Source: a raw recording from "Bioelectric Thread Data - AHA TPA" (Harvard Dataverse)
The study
The authors seed fibrin threads with human iPSC-derived cardiomyocytes (WTC-GCaMP6f line) and 5% cardiac fibroblasts, meant to carry excitation between pieces of heart tissue. The collection compares fabrication conditions such as cell density, purity and maturation protocol. This is one of repeated, non-independent trials on one thread, with or without pacing.

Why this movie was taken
To record the thread during 1.4 Hz electrical pacing, site logged as "top right"; culture in RPMI/B27 (inferred from file names). Four panels show one field. Top: voltage dye (di-4-ANEPPS), raw left, -dF/F (0-2%) right; dominated by motion and vibration, so not a reliable voltage readout. Bottom: GCaMP6f, raw left, dF/F (0-15%) right, brighter = higher calcium. Channel identities are inferred. Change is relative to a running resting baseline (2 s top, 4 s bottom), lightly smoothed and damped in dim areas. 12 pulses: first at 0.28 s, then every 0.714 s; a stimulus does not imply a response. 409 frames of 20 ms (averaged from 1 ms), 0-8.18 s, whole recording; 60 µm per pixel before 2x enlargement. Motion is uncorrected; use of a contraction blocker is not recorded; glow beside tissue may be scattered light.

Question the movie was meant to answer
Does calcium in the thread change during pacing, where and when, and how does any activity relate to the stimuli?

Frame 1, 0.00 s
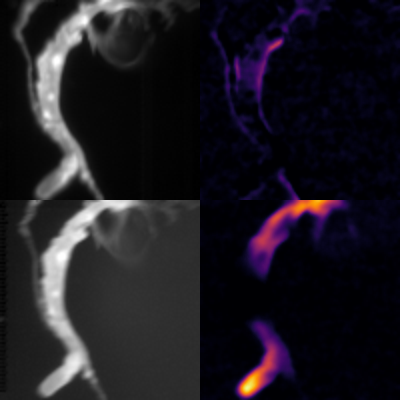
This is an engineered cardiac thread: a fibrin strand seeded with human iPSC-derived cardiomyocytes and a few cardiac fibroblasts. In cardiomyocytes generally, an action potential opens L-type calcium channels, the entering calcium triggers release from the sarcoplasmic reticulum, and the cell contracts until SERCA and sodium-calcium exchange clear the calcium. Gap junctions pass excitation to neighbours, so a well-coupled thread should carry each beat along its length. Immature iPSC cardiomyocytes also often fire spontaneously. Pacing at 1.4 Hz will test whether each stimulus raises calcium, reported by GCaMP6f, and whether that rise spreads or stays local.

The thread is already active, 0.28 s before the first listed pulse. Calcium is above its floor in the upper arch, fading partway down the thread, and highest in the stubby lower branch and its junction with the main strand, while the middle stretch stays near the floor although it is just as bright in the raw image. The pulse listed at 0.28 s cannot have caused this. In two unpaced recordings of this thread it fired only once in 8 s, so stimulation begun before the recording is a likelier source than a chance spontaneous beat. The gap could separate two waves or two independently active regions; one frame cannot tell rising from decaying calcium. The voltage panel's edge-hugging signal fits tissue motion better than depolarization.

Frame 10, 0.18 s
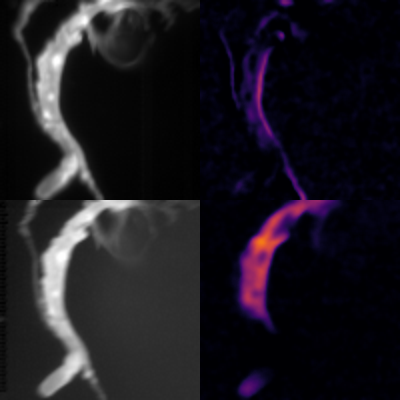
A calcium wave is travelling down the thread, from the upper arch into the main strand. The leading edge advances steadily through tissue that was at its floor, while calcium behind it falls at the far end of the arch, where it was highest. Sequential recruitment followed by upstream recovery suggests excitation passing from cell to cell, probably through gap junctions. At the stated 60 µm per pixel the front covers about 1.4 mm, close to 1 cm/s; it would be nearer 2 cm/s if the logged 12 mm field is the true width. Either is slow, much slower than native ventricular muscle and below the 6.4 cm/s reported for a paced engineered tissue with 5% cardiac fibroblasts [PMC7381987], consistent with immature or sparse coupling.

The lower branch is recovering: its calcium clears first from the junction and last at the tip, probably through SERCA and sodium-calcium exchange. The gap therefore more likely separates a previous wave's tail from this new front than two independent regions.

The wave precedes the listed 0.28 s pulse, so that pulse did not cause it. An earlier, unrecorded stimulus or spontaneous firing remains possible.

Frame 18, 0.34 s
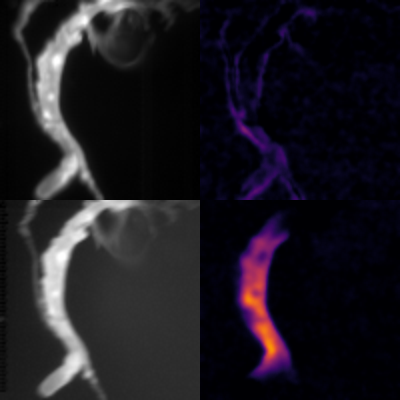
The calcium wave has reached the fork and is starting into the base of the lower branch, with a faint edge at the start of the thin distal strand. Tissue just above the junction rises from its floor to the strongest signal in the thread, while the upper arch falls, so release and then clearance sweep down in sequence. The front keeps its average pace of about 1-2 cm/s as it reaches the fork, so the added downstream tissue does not visibly load it down.

The 0.28 s pulse brings no new rise within 60 ms: the wave keeps its course and the arch keeps recovering. The far end of the arch, where waves enter the field, has just reached its calcium floor, so it is probably excitable again. If the stimulus acts outside the field, 60 ms may simply be too short for its response to arrive. The branch tip reached its floor shortly before this wave arrived, supporting two successive waves.

Two small spots stay low in relative calcium where raw fluorescence is brightest. Steady extra fluorescence there, perhaps from debris or dead cells, could dilute a roughly normal calcium rise, so they need not be non-responding.

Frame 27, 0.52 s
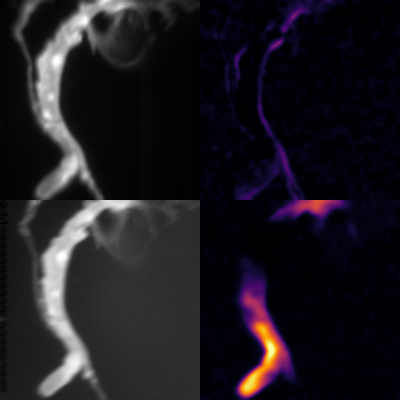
The thread now carries two calcium waves at once. The older wave crosses the fork and fills the lower branch, reaching its tip by about 0.40 s; calcium there keeps climbing to 0.52 s while the upper main strand clears. The fork therefore delays conduction little, if at all. The thin distal strand is only faintly recruited near its start, perhaps because it holds few cardiomyocytes; some of its faint signal may be light scattered from the fork.

A new rise appears at the far end of the upper arch by 0.40 s, strengthens, and by 0.52 s is spreading toward the main strand. The stretch of low calcium between the waves repeats the opening pattern, supporting successive waves rather than separate regions.

This onset follows the 0.28 s pulse by roughly 100-120 ms, near the logged pacing site. At about 1-2 cm/s, capture some 1-2 mm outside the field could explain the lag. The thread's rare unpaced beats started instead in the main strand and spread both ways, so entry from the arch already favours capture; later pulses must show whether the lag repeats.

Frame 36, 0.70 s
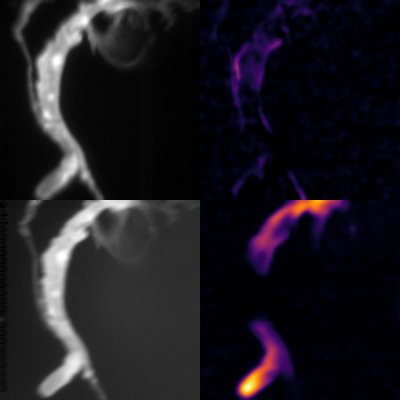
The second calcium wave is following the first down the thread at the same pace. Its front advances from the arch about 1.7 mm into the main strand at 60 µm per pixel (twice that on the 12 mm scale), again roughly 1-2 cm/s, while the older wave's trailing edge retreats almost as far toward the fork. The gap between them therefore stays fairly constant, near 1.5-3 mm, so the new front keeps entering tissue whose calcium has fallen. Clearance has passed the fork, and the branch tip, the last site recruited, now holds the highest calcium.

At the arch, calcium keeps climbing for about 280 ms after onset. This is slow for heart muscle, probably reflecting immature release machinery plus indicator kinetics.

No pulse falls in this interval. The arrangement nearly repeats the one at 0.00 s, giving a cycle near 0.7 s. That matches the pacing interval, but the rhythm predates the first listed pulse, so earlier unrecorded pacing could explain it; similarly timed spontaneous firing is less likely.

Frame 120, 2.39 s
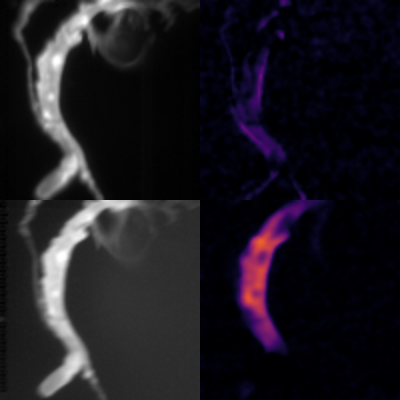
The thread is beating regularly, and its waves keep the same timing relative to the pulses. After the 1.71 s pulse, calcium is still at its floor at the far arch at 1.76 s but has risen by 1.86 s, a lag of about 50-150 ms that brackets the earlier 100-120 ms. The calcium pattern at 2.13 s nearly matches that at 0.70 s, two pacing intervals earlier. This strengthens the case for capture, with pacing that probably began before the first listed pulse.

Conduction has neither slowed nor failed: the front still moves at about 1-2 cm/s and crosses the fork into the lower branch. Calcium there peaks around 2.04 s and is near its floor by 2.39 s, as the next front nears the fork. That floor is the lowest level of the paced cycle: raw calcium is still falling when the next rise begins, with no flat rest, so clearance only just keeps pace.

A separate, slower event occurs in the thin side strand beside the arch. Calcium rises at one spot at about 1.05 s and creeps along the strand to the field edge by about 1.5 s, several times slower than the main wave, then fades over about 0.5 s or more while the main thread keeps its rhythm. This is probably a poorly coupled group of cardiomyocytes firing on its own.

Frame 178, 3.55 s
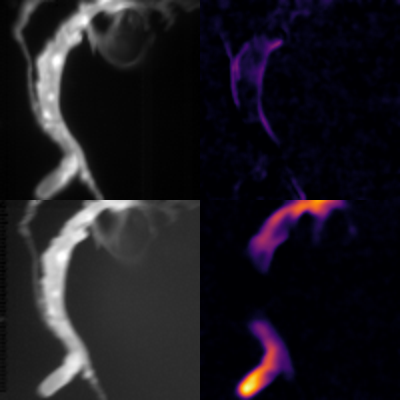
The thread is conducting one wave per pulse, with no visible sign of fatigue. Calcium at 3.55 s nearly repeats the pattern of 2.85 s in both extent and strength, so these consecutive beats show no obvious alternans, conduction slowing or block. Release and clearance balance within each cycle, although each new rise begins before calcium has levelled off.

After the 3.14 s pulse, the far arch is at its floor at 3.21 s and rising by 3.29 s, a lag of roughly 75-155 ms that again includes the first 100-120 ms. Any drift against the pulses since 0.28 s is therefore below about 50 ms, which favours capture; a free-running pacemaker would need a rate within about 2% of 1.4 Hz.

Each wave takes roughly 0.6 s to go from arch to fork and 0.7 s, about one cycle, to reach the branch tip, so the branch is only starting its response to one beat when the next begins at the arch. The fork and branch again show the largest relative rise, possibly reflecting denser cardiomyocytes or tissue geometry.

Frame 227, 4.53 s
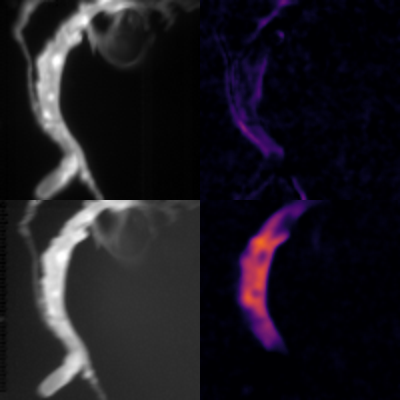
The thread completes another full beat without changing its behaviour. Calcium at 4.53 s closely matches that at 3.83 s, 0.70 s earlier, in both strength and extent. After the 3.85 s pulse, the far arch is at its floor at 3.91 s and rising by 4.01 s. That 60-160 ms lag again includes the original estimate, so this is a sixth beat consistent with capture.

At any one site, calcium stays clearly raised for about 0.5 s of the 0.71 s cycle: the arch rises from about 4.0 s, peaks near 4.27 s and is almost down to its floor by 4.53 s. At 1-2 cm/s, this gives an active stretch of roughly 5-10 mm, leaving the fork and branch at their lowest calcium now. Each pulse therefore arrives as the arch nears that floor. The floor is not full rest: raw calcium is still falling when the next rise cuts it off, whereas isolated unpaced beats of this thread take 0.6-0.75 s from peak to clear about 90% of their rise. Diastolic calcium is therefore probably somewhat raised. The same thread still followed 1.7 Hz pacing one for one but first dropped alternate beats at 1.8 Hz, so 1.4 Hz lies within, but not far inside, its limit.

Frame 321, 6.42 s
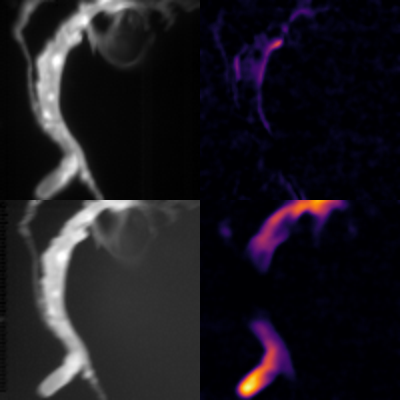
The thread is still conducting one wave per cycle, with no visible fatigue. Calcium at 6.42 s closely matches that at 5.71 s in strength and extent, and the 5.97 s pattern nearly matches 4.53 s, about two pacing intervals earlier. After the ninth pulse at 5.99 s, the far arch is at its floor at 6.05 s and rising by 6.16 s. That 60-170 ms lag again includes 100-120 ms, extending the phase lock across more than eight cycles and further favouring capture.

The thin side strand beside the arch fires again. Calcium rises at the same spot as in the first event, from about 6.1 s, and by 6.42 s is beginning to extend slowly along the strand. The two events start about 5 s apart, with seven thread beats between them, so this strand does not follow each pulse. It is probably a poorly coupled cardiomyocyte group with its own slow rhythm, or one that answers only an occasional pulse. The rise is seen in the raw calcium signal without a matching change in the other camera, so movement is an unlikely cause.

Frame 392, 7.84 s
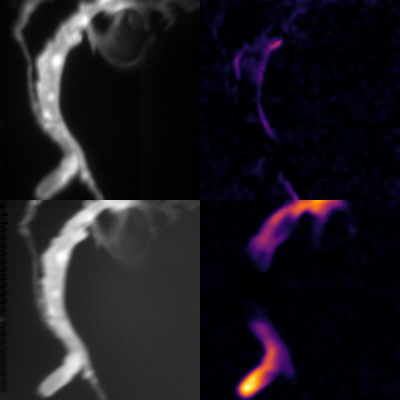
The thread keeps conducting one wave per cycle, with no sign of conduction failure. Two pacing intervals later, calcium at 7.84 s closely matches 6.42 s in strength and extent, so SERCA and sodium-calcium exchange probably still bring calcium down to the same floor between beats. The front again crosses the fork, and the branch fills last.

After the eleventh pulse at 7.42 s, the far arch is at its floor at 7.50 s and rising by 7.58 s. That 80-160 ms lag still fits a fixed phase, favouring capture.

The side-strand event finishes as its predecessor did: calcium creeps from the first spot toward the field edge, arriving at about 6.65 s and fading there by about 7.4 s. A third small site, at the upper right field edge, rises once from about 7.15 s, peaks near 7.35 s and decays by about 8.0 s. It stayed quiet during every earlier beat, so it is not the upstream source of the regular waves. Like the side strand, it is probably weakly coupled tissue firing on its own, because its raw calcium rises about 5% while the other camera shows no matching change.

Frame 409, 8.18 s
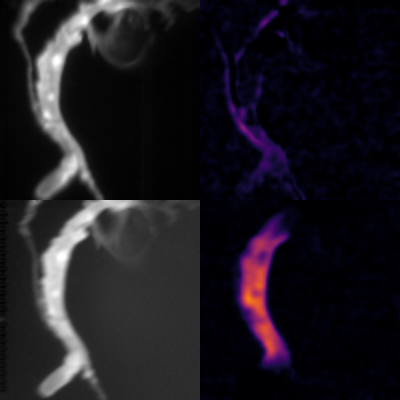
The thread ends the recording as it began, handing a calcium wave down the main strand to the fork. The front advances about 3 mm in 0.34 s at 60 µm per pixel (twice that on the 12 mm scale), still 1-2 cm/s, and is just crossing the fork at 8.18 s. The lower branch clears from fork to tip by about 8.12 s, so it has only just reached its floor before the next wave arrives. Behind the front, the far arch falls from its peak to its floor.

The twelfth pulse, at about 8.13 s, brings no new rise at the arch by 8.18 s, but the usual 100-120 ms lag outlasts the recording, so its response cannot be judged.

In the voltage panel, the edge signal switches from the inner to the outer side of the strand, fitting sideways movement and perhaps contraction.

Overall, calcium rises and falls once per cycle, travelling arch to branch at a fixed phase to the pulses. Because unpaced recordings of this thread show one beat in 8 s, starting in the main strand, a spontaneous rhythm matching 1.4 Hz from the arch is unlikely, and capture is the best explanation.

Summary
The main thread behaves as a single, coupled strip of cardiomyocytes. Calcium rises at the far upper arch, travels down the main strand, crosses the fork and fills the lower branch in about 0.7 s, probably by cell-to-cell excitation through gap junctions. That is about 1 cm/s at 60 µm per pixel, or 2 cm/s if the logged 12 mm field is right. The sites recruited first also clear first, probably through SERCA and sodium-calcium exchange. Waves are already running at 0.00 s, before the first listed pulse. At 0.52 s the old wave fills the branch while a new one starts at the arch.

The kymograph across the fork shows eleven complete beats with peaks from about 0.5 to 7.6 s, and a twelfth beginning at the end. They are evenly spaced by about 0.714 s, with nearly constant shape and strength. Each site stays clearly active for about 0.5 s, then calcium falls to the cycle's lowest level. It does not level off before the next rise, so clearance is probably incomplete. No beat is dropped, and alternans, block and progressive slowing are not evident. Two small sites outside the main thread fire separately: the side strand twice and the upper right field edge once.

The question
Largely answered. Calcium rises once per cycle, from arch through main strand to fork and lower branch (0.52, 2.39 and 8.18 s; kymograph). The thin distal strand responds only faintly near its start. Arch onset follows each of the first eleven pulses by about 120 ms, with a drift of about 10 ms; the twelfth comes too late to judge.

Capture is the best explanation. Two unpaced recordings of this thread show one beat each in 8 s, starting in the main strand and spreading both ways, whereas here every wave enters from the arch, near the logged pacing site. With 1.7 Hz pacing the thread also followed one for one at nearly the same lag, so each wave probably answers the latest pulse. The 0.00 s pattern already fits the train, so pacing probably began before the recording. Voltage at the stimulus site was not seen, so proof is indirect.

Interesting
1. Conduction is slow but reliable, crossing the fork with little or no visible delay. A similar engineered tissue with 5% cardiac fibroblasts conducted at 6.4 cm/s [PMC7381987]. Slowness could mean sparse coupling or low sodium current in immature cells. I am confident of the slowness, not its cause. Connexin-43 staining and partial sodium-channel block would test it.

2. The fork and branch show the largest relative calcium rise on every beat, while the thin distal strand barely responds. Cardiomyocyte density may differ, or thickness and steady background fluorescence may affect the ratio. The pattern is clear, its cause uncertain. Troponin and fibroblast staining, plus imaging with a contraction blocker, would help.

3. The side strand beside the arch fires at about 1.05 and 6.1 s. Both times calcium starts at the same spot and creeps to the field edge in about 0.5 s, some five times slower than the main wave. Two other paced recordings show similar pairs of events 5-5.5 s apart; the unpaced ones show none. It is probably a poorly coupled group with its own slow rhythm, perhaps encouraged by pacing. I am confident of the events, less of their trigger. Longer recordings with pacing switched on and off would test it.

